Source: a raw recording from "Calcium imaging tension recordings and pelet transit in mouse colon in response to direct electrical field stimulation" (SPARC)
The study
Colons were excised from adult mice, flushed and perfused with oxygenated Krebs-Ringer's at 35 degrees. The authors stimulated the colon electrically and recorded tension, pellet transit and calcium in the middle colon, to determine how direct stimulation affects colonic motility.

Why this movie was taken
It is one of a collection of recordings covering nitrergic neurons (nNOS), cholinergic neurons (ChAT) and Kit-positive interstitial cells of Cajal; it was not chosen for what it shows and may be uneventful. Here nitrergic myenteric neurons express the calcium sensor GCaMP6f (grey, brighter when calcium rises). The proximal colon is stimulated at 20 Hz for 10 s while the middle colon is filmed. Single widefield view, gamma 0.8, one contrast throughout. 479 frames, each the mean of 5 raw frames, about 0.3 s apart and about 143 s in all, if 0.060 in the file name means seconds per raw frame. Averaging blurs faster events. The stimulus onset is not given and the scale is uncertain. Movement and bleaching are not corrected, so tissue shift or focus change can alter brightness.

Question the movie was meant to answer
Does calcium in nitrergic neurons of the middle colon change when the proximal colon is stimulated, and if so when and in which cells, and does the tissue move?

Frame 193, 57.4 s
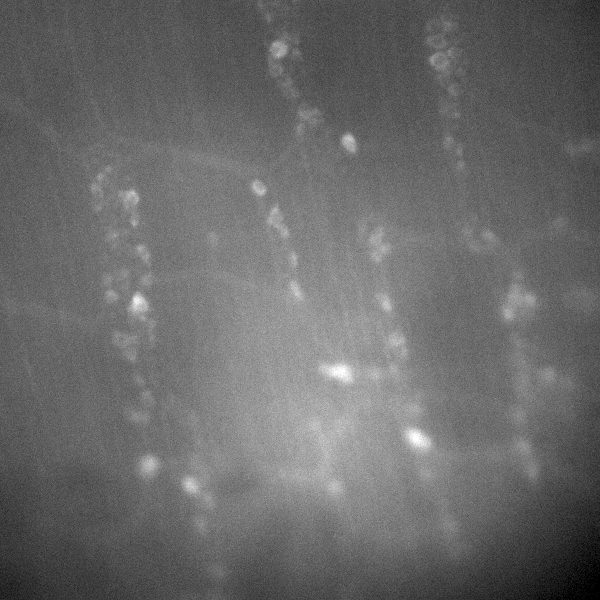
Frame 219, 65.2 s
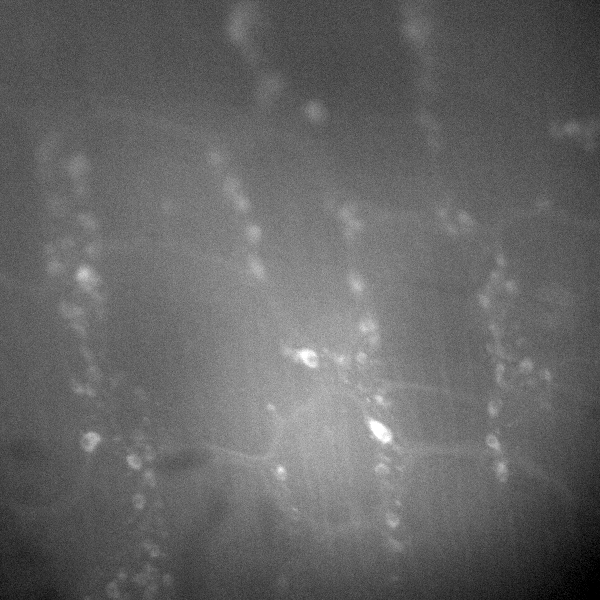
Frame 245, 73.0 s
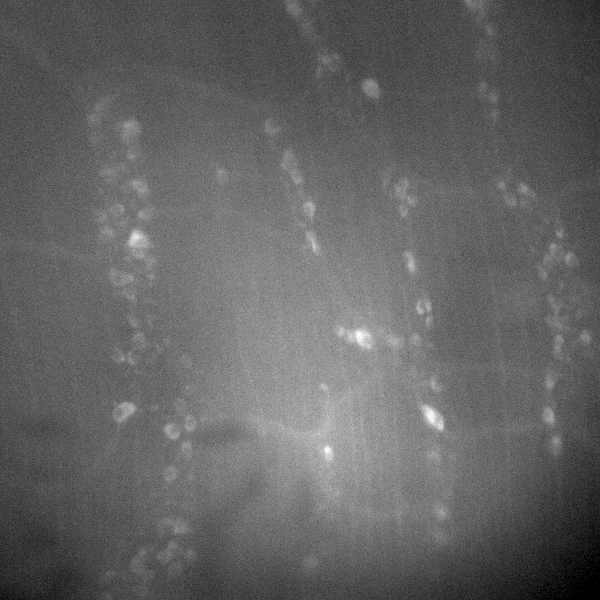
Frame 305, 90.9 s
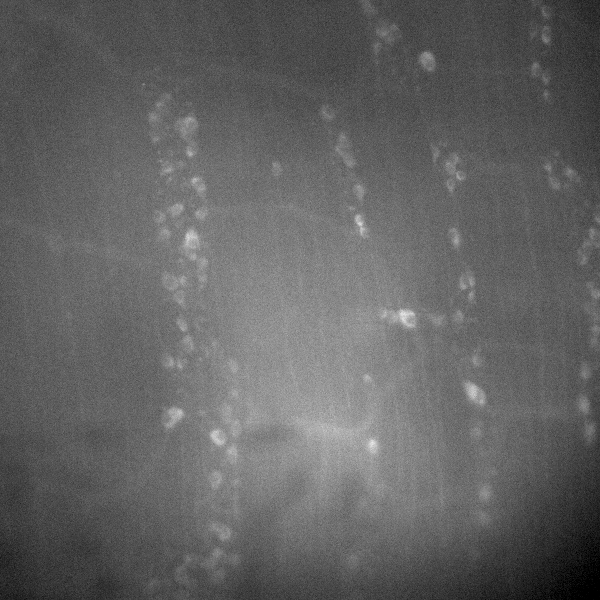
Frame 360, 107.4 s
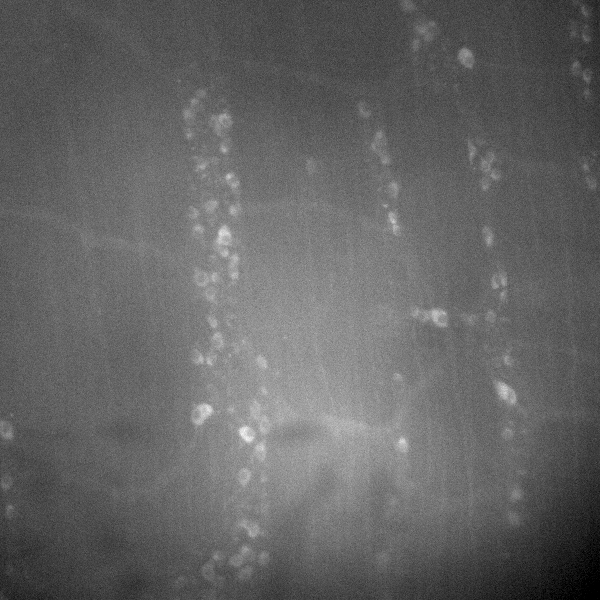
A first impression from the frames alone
Resting-bright nitrergic neurons seem to fall to their neighbours' level after the evoked response, then slowly regain their high signal. Seen: before the stimulus the ring-shaped soma far outshines its neighbours, and it reaches the display limit during the response. At 73.0-77.5 s it is resolved as a ring yet looks little brighter than the cells touching it. By about 82 s it stands out again, and by 106-110 s strongly. Its partner across the ganglion follows a similar course. High sensor expression or slow clearance alone does not predict a drop and recovery relative to close neighbours. Inference: these cells may have tonic resting calcium entry or firing that pauses for tens of seconds after a 20 Hz train, by after-hyperpolarization, lost drive or inhibition. That would weaken the notes' preference for sensor expression alone. Caveats: the ganglion also moved away from the best-lit area and tilted.

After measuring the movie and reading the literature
Neuron's apparent dimming is mostly moving tissue
One ring-shaped gut neuron seemed to fade to its neighbours' level after stimulation and then recover, but the tissue had slid into a darker part of the view, 22 of 24 tracked spots in the same ganglion dimmed with it, and above background it stayed about 1.7 to 1.9 times as bright as its two measured neighbours.

The claim was that two nitrergic neurons bright at rest, above all a ring-shaped soma, fall to their neighbours' level after the evoked response and regain their excess over tens of seconds, so that tonic calcium entry may pause. The tests that would settle the mechanism (a calcium-insensitive marker, paralysis, membrane potential, tetrodotoxin) cannot be run here. The test the first reader named, the soma-to-neighbour ratio in sharp frames, can be, and it went against the claim.

Seen: ring signal fell from 70 to 39 and returned to 66. Its ratio to one touching neighbour was 1.73, then 1.69, then 1.81; to a second 2.21, 1.91, 2.07; to their mean 1.95, 1.82, 1.93. In 18 of 18 choices of radius, background and gamma the ring stayed well above both neighbours. The partner rose relative to them. So 0 of 2 cells fell to neighbour level. The ratio does move in real events: 1.18 in the response, 3.3 just after.

The dip goes with position. The ganglion slid about 130 pixels left and crept back, and ring signal tracked its local background at r = 0.97. In the big ganglion 22 of 24 tracked spots dimmed, while 7 of 12 on the right brightened. Across 36 spots the change followed background (rho 0.73), not resting brightness (rho 0.02). Of six resting-bright spots, the three carried into light brightened and the three carried out dimmed.

Against my reading: signal fell more than background (0.67 versus 0.81 in the ganglion), dimming was uneven (0.44-1.05), and the ring fell about 3-13% against one neighbour in every variant. Focus, tilt or an undershoot shared by many cells may therefore add to the lighting effect; the ratio cannot see a shared change, and the lighting models are weak.

Three other nitrergic movies give equal bright and dim group medians in usable frames. One has a weak rank trend, and one showed a bright-cell fall in a window that includes displaced, blurred frames.

Averaging five raw frames cannot make a dip of tens of seconds. Viewing stills with background left in can: total brightness ratio goes 1.18, 1.09, 1.19.

The nearest paper opened, PMC11937701, reports nitrergic 'off' neurons that pause during contractions and warns of cells leaving focus. Nothing biological is left as new. The movie gives no reason to abandon sensor expression as the source of resting brightness, and does not prove it.

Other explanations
1. Selective pause of tonic calcium in resting-bright cells. For: ring/D down in 18 of 18 variants; ring/mean down about 6-7%. Against: ring/C nearly unchanged, partner ratio rises, 3 of 6 resting-bright cells brighten, no repeat in 3 movies. About 3%.

2. Undershoot shared by many nitrergic somata, which a ratio cannot see. For: signal fell more than background on both sides of the field; background-proxy model median 0.81 in 241-262 and 0.92 late; position-matched neighbour C 0.82-0.92. Against: position model 0.93 then 1.00; at matched positions in 262-310 ring, C, D and partner are 0.95, 0.92, 0.97, 1.09. Models are weak (R2 0.28, 0.17). As the main cause about 8%; as a minor contributor it is open.

3. Defocus or tilt alone. For: sharpness fell around 180-200. Against: by 241-250 it equals baseline (0.169 vs 0.170) with signal still low. As the main cause about 3%; a likely contributor.

4. Bleaching. Against: ganglion median recovers to 0.92. About 1%.

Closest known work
Nearest: PMC11937701 (opened). Same: nitrergic GCaMP6f neurons of mouse middle colon, 20 Hz proximal EFS, contraction, and 'off' cells (52.6%) whose low-amplitude activity stops during contractions. Differs: that is cessation of roughly 1 Hz transients, not a loss of resting brightness for tens of seconds. It also says cells may leave the focal plane and give downward deflections even after motion subtraction, a related artefact. Nothing biological is left as new.

PMC4639702 (opened, targeted passages): nNOS-GCaMP3 colon with displacement and distortion correction; no correction for uneven lighting seen in those passages.

Other hits seen as titles and openings only.

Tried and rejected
- First soma tracks misplaced by about 14 px; redone with an overlay check. Cell E slips to another soma after about frame 205 and is not used.
- One script failed for memory.
- Lighting models fit weakly (R2 0.28, 0.17).
- Automatic tracks include errors (cell 28 excluded; cell 21 excluded from the ganglion rank test) and spots on nerve bundles, so field counts are approximate.
- The statement in my first draft that all cells dimmed by about the same factor was too strong: range 0.44-1.05.
- The 20_0921 effect in a check (rho -0.46) vanished in frames 222-246.
- Ratios during the evoked response are limited by clipping of ring and partner.
- Processing: averaging 5 raw frames blurs the roughly 1 Hz transients, so loss of those cannot be judged, but it cannot create a dip lasting tens of seconds. Judging single stills with background left in can create the impression of equality.

